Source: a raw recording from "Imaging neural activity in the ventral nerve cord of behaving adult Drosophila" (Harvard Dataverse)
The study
The authors open the dorsal thorax of adult flies and use two-photon microscopy to record nerve cord neurons while the tethered fly moves its legs on an air-supported ball.

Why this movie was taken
It is one whole trial from a collection made to assess the functional properties of MDNs, descending neurons whose artificial activation was already known to make flies walk backwards. Left: x-z cross-section of the neck connective, 0.145 µm/px horizontally; vertical is depth, scale unknown, and optics elongate spots. Spots are not individually identified and may include other axons; fly left/right is unrecorded. Cyan is GCaMP6s (calcium), red is tdTomato (activity-independent), white is both; changes shared by both suggest tissue motion, which is not corrected. Right: simultaneous infrared side view; yellow is a computed tint on pixels that moved during that frame. Video covers 0.8-245.4 s (otherwise black). 300 frames, 0.821 s apart, 0-245.4 s; each left image is a smoothed mean of 2 scans, each right image a single snapshot, so steps and walking direction are not resolved. The flow sensor shows no air puff; there is no control group.

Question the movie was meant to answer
Does calcium in these axons change during spontaneous behaviour, and how do any changes relate to the fly's movements?

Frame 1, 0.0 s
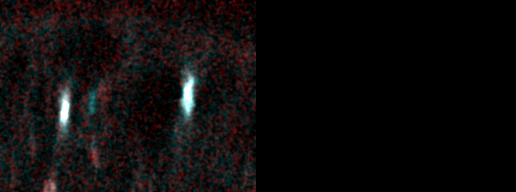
The neck connective carries descending axons from the brain to the leg circuits of the ventral nerve cord, and here it is cut in cross-section, so each labelled axon appears as a spot stretched in depth by the optics. From other work, moonwalker descending neurons are two pairs of brain cells (PMC8298091) whose axons run down on the side opposite the cell body and target the circuits of all three pairs of legs (PMC13384506), where their spikes recruit the premotor networks for backward walking. Spikes passing along an axon open voltage-gated calcium channels, and GCaMP6s reports the calcium over about a second or more, blurring single spikes into slow rises and decays. TdTomato stays constant, so it separates calcium changes from tissue movement.

Two strongly labelled axons, or tight bundles, lie about 17-18 µm apart, probably on opposite sides of the connective. Both carry both markers. A fainter profile about 4 µm from one of them is mostly GCaMP6s, while deeper profiles are mostly tdTomato; any of these could be other axons. Brightness here also depends on expression and focus, so a single frame cannot say whether the axons are active or at rest. The fly's behaviour is still unseen because its video has not begun. The trial asks whether calcium in these axons follows spontaneous movement.

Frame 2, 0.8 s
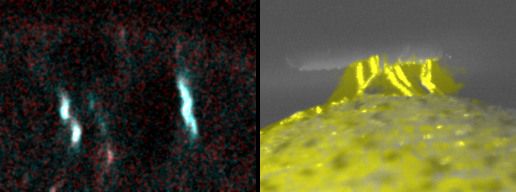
The fly is moving its legs vigorously against the ball: motion tint covers several legs, the space they sweep through and much of the ball's surface, so the leg motor circuits of the nerve cord are active. Whether it is walking, and in which direction, cannot be told, and its state before the video began is unknown.

The connective is being shifted at the same time. One strongly labelled axon now appears as two offset pieces just under 2 µm apart across the connective, the other is slanted, and a deeper, mostly tdTomato profile lies about 2 µm to the same side. Both markers bend together, so this is tissue displacement during scanning rather than axons changing shape or splitting. Contracting thoracic and leg muscles probably tug on the cord.

Neither main axon shows a clear GCaMP6s change separable from this motion. A calcium rise remains possible, but movement alone explains what is seen.

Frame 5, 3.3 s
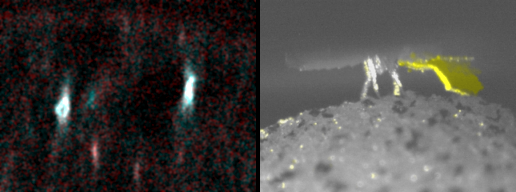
The fly stops driving the ball and shifts to a more local movement. At 1.6 s most legs and the ball still carry motion tint; by 2.5 s the ball has nearly stopped, and by 3.3 s several legs stand almost untinted while a leg at one end of the body is extended and sweeping. The nerve cord is therefore steadying some legs while moving others, as in grooming or a postural adjustment, though neither is confirmed here.

The connective settles partly as the fly does. The axon that appeared in two pieces is still split at 2.5 s but is nearly one profile at 3.3 s, and the deeper tdTomato profile has returned about 2 µm. This supports muscle contractions tugging on the cord; some splitting may come from averaging two scans at shifted positions.

Both main axons keep strong GCaMP6s and tdTomato signals throughout, and GCaMP6s is still as high relative to tdTomato at 2.5 s as at 1.6 s. At 3.3 s it slips slightly in both, most clearly in one, so the stop comes with calcium high and perhaps just starting to fall.

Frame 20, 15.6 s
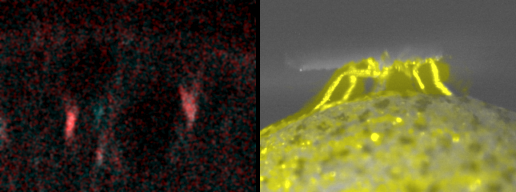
Calcium falls in both main axons, mostly while the fly stands, with one partial rebound when it drives the ball again. GCaMP6s exceeds tdTomato at 3.3 s and slips below it by about 6 s. It partly recovers at 8.2-9.0 s, then fades steadily to about a third of tdTomato or less by 15.6 s. The nearby GCaMP6s-rich profile stays visible, so displacement, defocus or general loss of GCaMP6s detection explains this poorly. The early signal therefore included raised calcium from recent spiking. The parallel fall suggests that shared drive to the two axons was withdrawn, with a brief renewal near 8-9 s; accumulated calcium may also have cleared slowly.

The ball is almost still from 3.3 to 6.6 s and again from 10.7 to 14.0 s, when the fly mostly sweeps one leg in the air. It drives the ball in between, at 8.2-9.8 s, when the rebound occurs. Vigorous driving then resumes at 14.8-15.6 s with GCaMP6s at its lowest, so leg movement alone does not require high calcium, and standing or sweeping one leg does not sustain it. At 9.8 s both axons and the smaller profile appear doubled by about 2 µm, consistent with the connective jumping between averaged scans.

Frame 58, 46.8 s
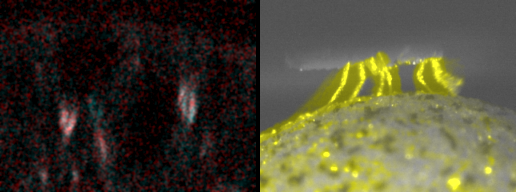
Calcium rises strongly and together in both main axons, then largely clears. GCaMP6s stays very low until about 18 s and shows a brief partial rise at 19.7-21 s that clears within about 3 s. A smaller swell follows near 30 s. At 36.1 s it is still low, by 36.9 s it has jumped in both axons, and it climbs to a peak near 41 s, when it dominates over tdTomato; by 46.8 s it is below tdTomato again. At 41.9 s each axon appears as two pieces, about 3.5-6 µm apart, because the connective moved between or during the averaged scans. All the pieces are GCaMP6s-rich, however, and tdTomato shows no matching gain, so displacement alone does not explain the rise. The axons were probably driven by a shared burst of input, and the later decline suggests that firing eased while calcium was cleared.

The legs move at every sampled moment. The ball carries heavy motion tint when calcium is low (26.3 and 31.2 s) as well as when it is high, so vigorous movement alone does not predict the rise. A particular action, such as a backward step, could still accompany it, but these snapshots cannot show direction.

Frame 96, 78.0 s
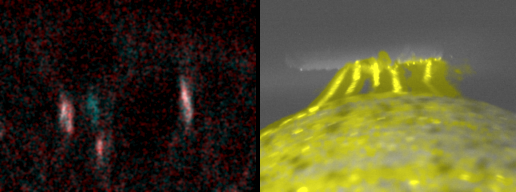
Calcium finishes falling in both main axons, then rises again in two successive peaks, so their shared drive appears to come in repeated bouts. GCaMP6s is low from about 49 to 65 s apart from a blip near 59 s, and tdTomato dominates. It starts up at 65.7 s, peaks strongly at 70.6 s, drops below tdTomato by 73-74 s, peaks again more weakly at 74.7-75.5 s and has fallen well below tdTomato by 78.0 s. TdTomato stays visible without a matching swing, so renewed spiking, in two bursts, is the likelier cause.

The smaller GCaMP6s-rich profile also fades near 57-62 s and is clearer afterwards. Either its calcium also varies or it leaves focus; without clear tdTomato, it is a weak control.

The legs move at every sampled moment. The ball slows at 68.1 s while calcium climbs, yet is strongly blurred at 69.8 s as calcium goes on climbing, and also at 51.7 s when it is low. At 67.3 s the connective is displaced by about 5-6 µm, doubling all three profiles; a similarly large jump accompanied the 41.9 s peak. Calcium may therefore accompany a particular forceful body movement, but two coincidences cannot establish that.

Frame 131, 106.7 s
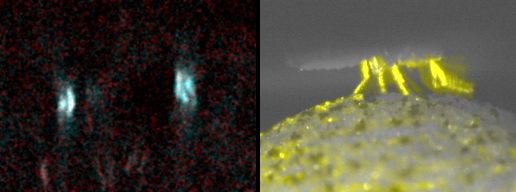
Calcium surges in both main axons twice, and the first surge begins as the fly comes to a complete stop. After a modest rise at about 82-84 s, GCaMP6s is low at 89.5 s while the fly drives the ball. At 90.3 and 91.1 s the ball and nearly all legs are motionless, and over just those samples GCaMP6s climbs until it matches or exceeds tdTomato in both axons. It peaks at 91.9 s as the legs start again, and clears over about 5 s. Because calcium rises while the legs stand, this drive does not depend on overt stepping; it may accompany the command to stop, or prepare the next movement.

The second surge starts differently. GCaMP6s is low through 105.0 s, raised by 105.9 s while the ball is still driven hard, and dominant at 106.7 s, when the ball has slowed. Each surge develops within about 2-2.5 s without a matching tdTomato swing, so firing probably came in short shared bursts. No leg reaches far along the ball at 91.9 or 106.7 s, as one does at 78.0, 87.8 and 96.8 s. Backward walking remains unproven.

Two earlier ideas weaken: a 3-4 µm jump at 87.8 s accompanies low calcium, and the smaller GCaMP6s-rich profile persists at 96.8 s but nearly vanishes at 106.7 s, so it does not simply follow the main axons.

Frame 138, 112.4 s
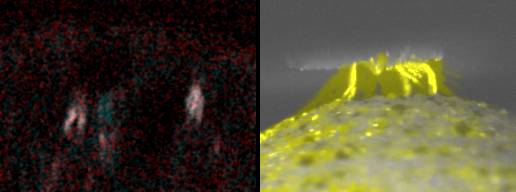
Calcium in both main axons declines steadily from the 106.7 s peak, through a stop and on into the restart. At 107.5-109.2 s the ball is still and most legs are planted, while a leg at one end sweeps in the air, perhaps grooming. GCaMP6s exceeds tdTomato at the start of this stop and is close to it by 109.2 s. By 110.0 s all legs and the ball are moving, with little further change at that sample; the decline then continues until tdTomato leads at 111.6-112.4 s.

The smooth decay over about 5 s, at a pace unaffected by stopping or restarting, suggests that most of the firing came before the ball stopped and that calcium was simply clearing. The burst near 106 s could therefore have helped end the bout of driving or carried a brief backward push just before it, as GCaMP6s lags spiking. Sustained backward walking cannot explain calcium at a still ball.

The smaller GCaMP6s-rich profile remains visible as the main axons dim, again indicating at least partial independence. One main axon carries more GCaMP6s than the other throughout, by about the same proportion at 106.7 and 110.0 s, so this probably reflects expression rather than timing.

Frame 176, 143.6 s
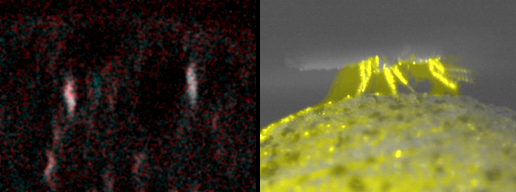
The main axons stay quiet for about 20 s while the fly keeps driving the ball, then share one moderate transient. GCaMP6s is modest at 117.4 s, and tdTomato dominates both axons, with only small flickers, until 138.7 s. Within one sample, at 139.5 s, GCaMP6s rises to about match tdTomato; it stays raised through 141.2 s, peaking at 140.3 s, and by 143.6 s is partly cleared. Shared drive to the axons was probably withheld and then briefly returned, while other pathways sustained the leg motor circuits. The long, low-calcium stretch with moving legs and ball strengthens the case that vigorous driving does not need these axons. A brief slowing of the ball at 113.3 s also passes without a rise.

At 138.7 s the connective jumps about 5.5 µm, doubling both axons, with calcium still low but about to rise; body movement could have accompanied the start of this transient, yet GCaMP6s gains against tdTomato, so it did not create it. The absence of a far-reaching leg, linked to surges in the 106.7 s note, also occurs at low calcium (123.1 and 133.0 s) and may reflect only stride phase.

The smaller GCaMP6s-rich profile remains visible at 128.0 and 138.7 s, again apart from the main axons.

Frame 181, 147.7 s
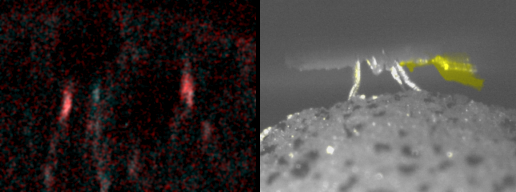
Calcium in both main axons finishes clearing as the fly stops driving the ball. The tail of the 139.5-141.2 s transient fades over about 3 s, and by 146.9 and 147.7 s both axons are mostly tdTomato, so no new drive arrives with this stop.

The legs and ball still move at 144.4 and 145.3 s, the ball slows at 146.1 s, and by 146.9 s it is nearly still. Most visible legs are then planted while one at the end of the body sweeps in the air, perhaps grooming. The posture closely resembles 107.5-109.2 s, when calcium was higher but already falling. Pausing or local leg movement therefore does not itself keep these axons active, and a stop need not come with a burst, unlike the one at 90.3-91.1 s.

Both axons look bent or split at 144.4-145.3 s but compact once the fly stops, again consistent with movement tugging on the connective. The smaller GCaMP6s-rich profile stays visible as they dim.

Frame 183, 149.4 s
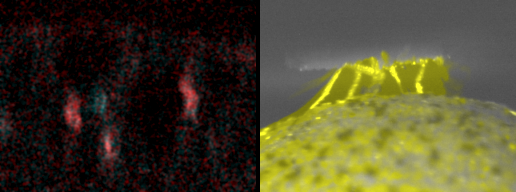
The fly resumes driving the ball while both main axons stay quiet, so the leg circuits are probably being restarted by input from elsewhere. At 148.6 s several legs begin to move, the leg that was sweeping in the air is lower and the ball starts to turn; by 149.4 s all visible legs and the ball are in vigorous motion. Both axons remain mostly tdTomato, with no GCaMP6s rise before or during this start. Movement initiation therefore shows no sign of needing a strong burst in these axons, though GCaMP6s lag could still hide a late or brief one.

The connective shifts again as the legs start: both axons move slightly in the same direction and look broader and more bent. A deeper, mostly tdTomato profile now stands out about 5 µm to the side of one main axon. It has probably been carried into the imaged plane, since neither a calcium change nor growth would make tdTomato appear this fast. The smaller GCaMP6s-rich profile persists.

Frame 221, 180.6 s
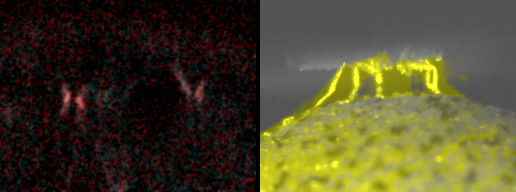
Shared drive to the two main axons returns after about 15 s of low calcium, as one transient lasting roughly 10-12 s. GCaMP6s is low through 157.6 s, raised in both by 159.2 s, strongest at 162.5 s and about level with tdTomato at 165.0 s. It is low again by 169.9 s and very low by 175.6 s. TdTomato stays visible in both throughout, so renewed spiking, then slowing or stopping as calcium cleared, is the likeliest cause. By 180.6 s both markers are dim, making displacement or defocus a contributor there, though tdTomato still predominates.

The legs move at every sampled moment, and the fly never stops. The ball carries less motion tint at 161.7 s, one sample before the peak, but it is heavily tinted and blurred at 160.9 s when calcium is already raised and at 163.3 s when it is still high. The transient therefore cannot be put down to slower driving, although a brief slowing or a different step could contribute. Direction remains unknown.

The axons appear doubled by about 2-3 µm at raised, falling and low calcium, so connective movement does not account for the transient.

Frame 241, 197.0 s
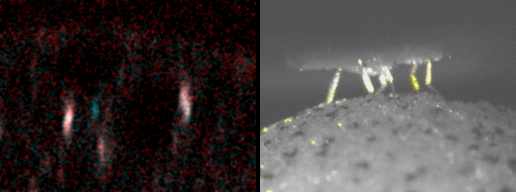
Shared drive to the two main axons returns weakly and briefly, then again as the fly stops. GCaMP6s roughly matches tdTomato in both axons at 183.0 s, but tdTomato predominates again by 188.8 s and through 196.1 s. Both markers brighten between 180.6 and 183.0 s, so refocusing contributes, but GCaMP6s gains more, favouring a modest calcium rise. By 197.0 s GCaMP6s has partly recovered in both axons, well short of a surge.

The fly moves its legs and the ball through 195.3 s; the first small rise thus occurs during continued driving. At 196.1 s the ball is slowing and calcium is still low; by 197.0 s the ball is nearly still and the legs have only slight motion tint, with no obvious sweeping leg. Reduced drive to the leg motor circuits may let the fly stand. The second rise first shows in this still sample, as at 90.3 s, so the axons were probably recruited around the moment of stopping, though GCaMP6s lag leaves the exact order open.

The axons become compact with the stop, and the smaller GCaMP6s-rich profile and a deeper tdTomato profile stand out more clearly, consistent with the connective settling back into the imaged plane.

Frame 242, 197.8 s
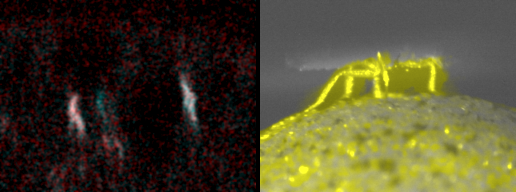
The fly goes from standing to vigorous stepping within one sample, so the leg motor circuits are recruited abruptly and across several legs. At 197.0 s the legs carried only slight motion tint on a nearly still ball. By 197.8 s every visible leg, the space they sweep and much of the ball are tinted, and a leg at one end reaches far out along the ball.

Unlike the restart at 149.4 s, both main axons begin this one with partly raised GCaMP6s, and the rise continues. One gains slightly but still leans toward tdTomato, while the other gains more and is about balanced. Modest drive to these axons therefore spans the stop and the restart, resembling on a smaller scale the rise through the 90.3-91.9 s stop. That does not show that it caused either, and direction is unknown.

Both axons shift about 0.5-1 µm the same way and slant together, and the smaller GCaMP6s-rich profile moves with them, again consistent with movement tugging on the connective.

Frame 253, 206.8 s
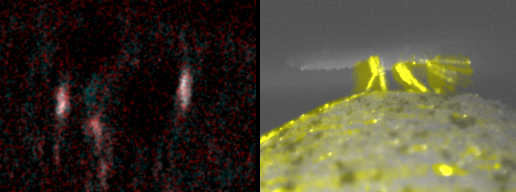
Drive to the two main axons stays weak while the fly keeps stepping, so the restart at 197.8 s is not followed by a surge. GCaMP6s slips slightly by 199.4 s, recovers in both axons to roughly match tdTomato at 201.1 s, then falls until tdTomato predominates at 203.5 and 205.2 s. The two axons change together, suggesting a small shared burst that soon ended. The ball slows at 200.3 s, just before this bump. By 206.8 s GCaMP6s is partly back; it gains against tdTomato over two samples in both axons, so a second modest calcium rise is beginning rather than a simple return to focus.

Several legs and the ball move at most moments to 205.2 s, with calcium both intermediate and low, again showing that sustained driving does not require strong activity here. At 206.8 s the fly's posture has changed: no leg reaches far down the ball, and one at the opposite end appears to sweep in the air.

Both axons look doubled or V-shaped at 199.4 and 201.1 s, with pieces of one about 2 µm apart, as expected from connective movement during vigorous stepping.

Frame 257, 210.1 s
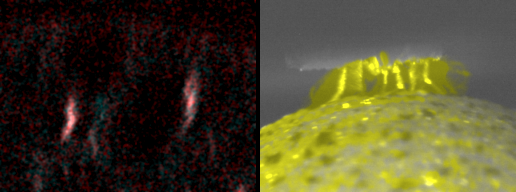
Shared drive to the two main axons makes one more small, brief bump and then subsides. GCaMP6s comes close to matching tdTomato at 207.6 and 208.5 s, but tdTomato predominates in both by 210.1 s. The axons are compact at 208.5 and at 210.1 s, so focus alone explains this fall poorly, and the bump is probably a real but modest calcium rise.

The fly keeps moving its legs throughout. From 207.6 to 209.3 s several are bent or repositioned beneath the body while the ball turns relatively slowly; by 210.1 s vigorous driving has resumed and the ball is heavily tinted and blurred. This loosely supports recruitment during slower or interrupted driving, as at 91.9 and 106.7 s, but GCaMP6s lag and unknown direction leave the action unidentified.

Both axons split by about 2-4 µm at 207.6 and 209.3 s, again consistent with leg movements tugging on the connective.

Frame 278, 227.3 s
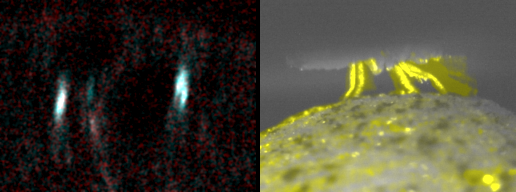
Shared drive to the two main axons returns strongly after about a minute of only small bumps. GCaMP6s first matches tdTomato at 213.4 and 215.9 s, just after the ball slows at 212.6 s, then tdTomato predominates again and GCaMP6s is lowest at about 219-220 s. By 224.9 s GCaMP6s dominates both axons, and it still does at 227.3 s. The surge develops within about 3 s and tdTomato makes no matching gain, so a burst of spiking is the likeliest cause.

Here calcium runs largely opposite to the vigor of ball driving. The ball moves less at the small rise and, for most samples, from 224.1 s through the surge, but is streaked or heavily tinted at 218.3 and 221.6 s, when calcium is lower. During the surge the legs still move but are held in bunched postures, and the leg reaching far along the ball at 218.3 and 221.6 s is drawn in. This repeats the pattern at 91.9 and 106.7 s, favouring recruitment during slower or different stepping. Backward steps are possible but unresolved, and slowing without a rise (113.3 s) and surges with a fast ball (69.8 s) remain exceptions.

One axon splits by about 2 µm at 224.9 s, but both pieces are GCaMP6s-rich.

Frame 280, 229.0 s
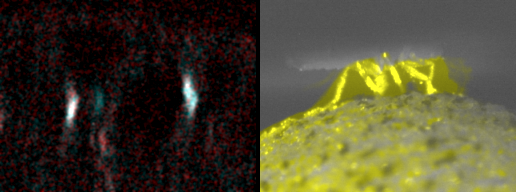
The fly briefly stops driving the ball in the middle of a calcium surge, then restarts, and drive to the two main axons probably begins to ease. At 228.2 s the ball is almost still and the visible legs are planted, except for one at the end of the body that sweeps in the air, perhaps grooming. Both axons are still bright in GCaMP6s. By 229.0 s all visible legs and the ball move vigorously, and GCaMP6s has slipped relative to tdTomato, more in one axon than in the other. That difference is small and may reflect motion.

This resembles the surge, stop and restart at 106.7-110.0 s. Here calcium was already high by 224.9 s, about 3 s before the stop, so pausing did not trigger it. The axons were more likely recruited by something during the preceding slower leg movements, with GCaMP6s outlasting it. Direction remains unresolved.

Both axons shift about 0.5-1 µm the same way and slant as stepping resumes, again consistent with movement tugging on the connective.

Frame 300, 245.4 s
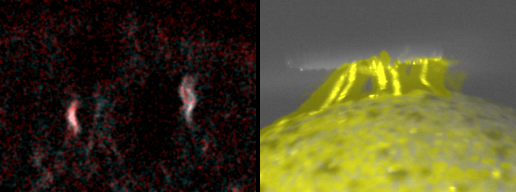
The latest surge ends: drive to the two main axons probably eases, with one small rebound, while the leg circuits keep the fly stepping. GCaMP6s loses its lead in both axons by 231.4 s, recovers to roughly match tdTomato at 234.7 s, then falls until tdTomato predominates from 237.2 to 242.9 s. At 245.4 s both remain mostly tdTomato, one a little less so, too small a difference to call a rise.

The small rebound coincides with a sharper, probably slower ball than in the samples just before, but the ball moves no faster at 239.7 s when calcium is low. Slower driving is therefore not sufficient to recruit these axons. Pieces of one axon lie about 2-4.5 µm apart at 234.7-239.7 s, across both calcium states, as expected from connective movement.

Across the trial, calcium in both axons changed in shared, spontaneous bouts lasting seconds. Vigorous driving did not require them; a specific action such as backward stepping, or a role around stopping, remains plausible but untested here.

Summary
Moonwalker descending neurons carry commands from the brain through the neck connective to leg premotor circuits. Spiking raises axonal calcium, which GCaMP6s reports over seconds; tdTomato helps separate it from tissue displacement.

Two main axons about 17-18 µm apart, probably on opposite sides, changed together. GCaMP6s was strong at the start and, after a partial rebound at 8-9 s, had fallen by 15.6 s. It surged around 41, 70.6 (with a weaker peak at 75), 91.9, 106.7, 162.5 and 225-228 s, with smaller rises near 19.7, 83, 140, 183, 197.8, 201, 208, 214 and 234.7 s. Several surges developed within 2-3 s without a matching tdTomato gain, so shared bursts of input are likely. The axons were mostly quiet from about 117 to 139 s and 145 to 158 s.

The legs moved at most sampled moments and drove the ball with or without high calcium. The fly stopped driving the ball seven times, near 3.3, 10.7, 90.3, 107.5, 146.9, 197.0 and 228.2 s, often while sweeping one leg. Its movements tugged on the connective by up to about 6 µm, splitting or bending axon profiles.

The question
Partly. Calcium in both axons changes during spontaneous behaviour: compare dominant GCaMP6s at 41.9, 91.9, 106.7, 162.5 and 224.9 s with predominant tdTomato at 62.4, 101.8, 133.0 and 147.7 s.

The relation to movement is loose. Vigorous driving does not require high calcium (15.6, 123.1-138.7, 149.4 s). On average calcium is somewhat higher around stops and when the ball moves less. It rose as the fly stood motionless at 90.3-91.1 s, and was already high before the stops at 3.3, 107.5 and 228.2 s. But a stop also came with low, falling calcium (146.9 s), a slow ball without a rise (113.3 s) and rising calcium with a fast ball (69.8 s). A second trial of this fly shows the same average tendency; one trial of another fly, which stops often, does not. Backward walking is plausible but untested, because step direction, axon identity and a control group are missing, and GCaMP6s lags spiking.

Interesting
1. The two main axons rise and fall almost in lockstep (correlation 0.96 for GCaMP6s relative to tdTomato), suggesting common brain input or coupling between the neurons. Other work reports gap junctions that synchronise the four adult cells (PMC13001486, preprint). I am confident of the covariation, less of its cause, since both share the same tissue motion. Faster, motion-corrected ratio imaging, then silencing candidate inputs or gap junctions, would test this. In another fly of this dataset an air puff was followed within about a second by a rise in both axons, so shared sensory drive is possible.

2. Calcium sometimes rises at, or is raised before, a stop (90.3-91.9, 106-108, 196.1-197.8, 225-228 s). The axons may help interrupt walking, carry a brief backward push, or prepare the next movement. Moonwalker neurons connect to Pair1 neurons, whose activation arrests forward walking in adults (PMC8298091), which makes the first idea reasonable. Confidence is low, with few stops and coarse sampling. Ball tracking aligned to many stops, and silencing these neurons, would separate them.

3. A smaller GCaMP6s-rich profile, with little tdTomato, often persists as the main axons dim (15.6, 110.8-112.4, 147.7 s) and nearly vanishes at 106.7 s. Its signal varies far less than theirs (about 1.3-fold against 3-fold) and follows them only weakly. It may be another neuron's axon with its own activity, or its changes may reflect focus or spill-over from its neighbour. I am moderately confident it is mostly independent; volumetric imaging and tracing to its cell body would identify it.

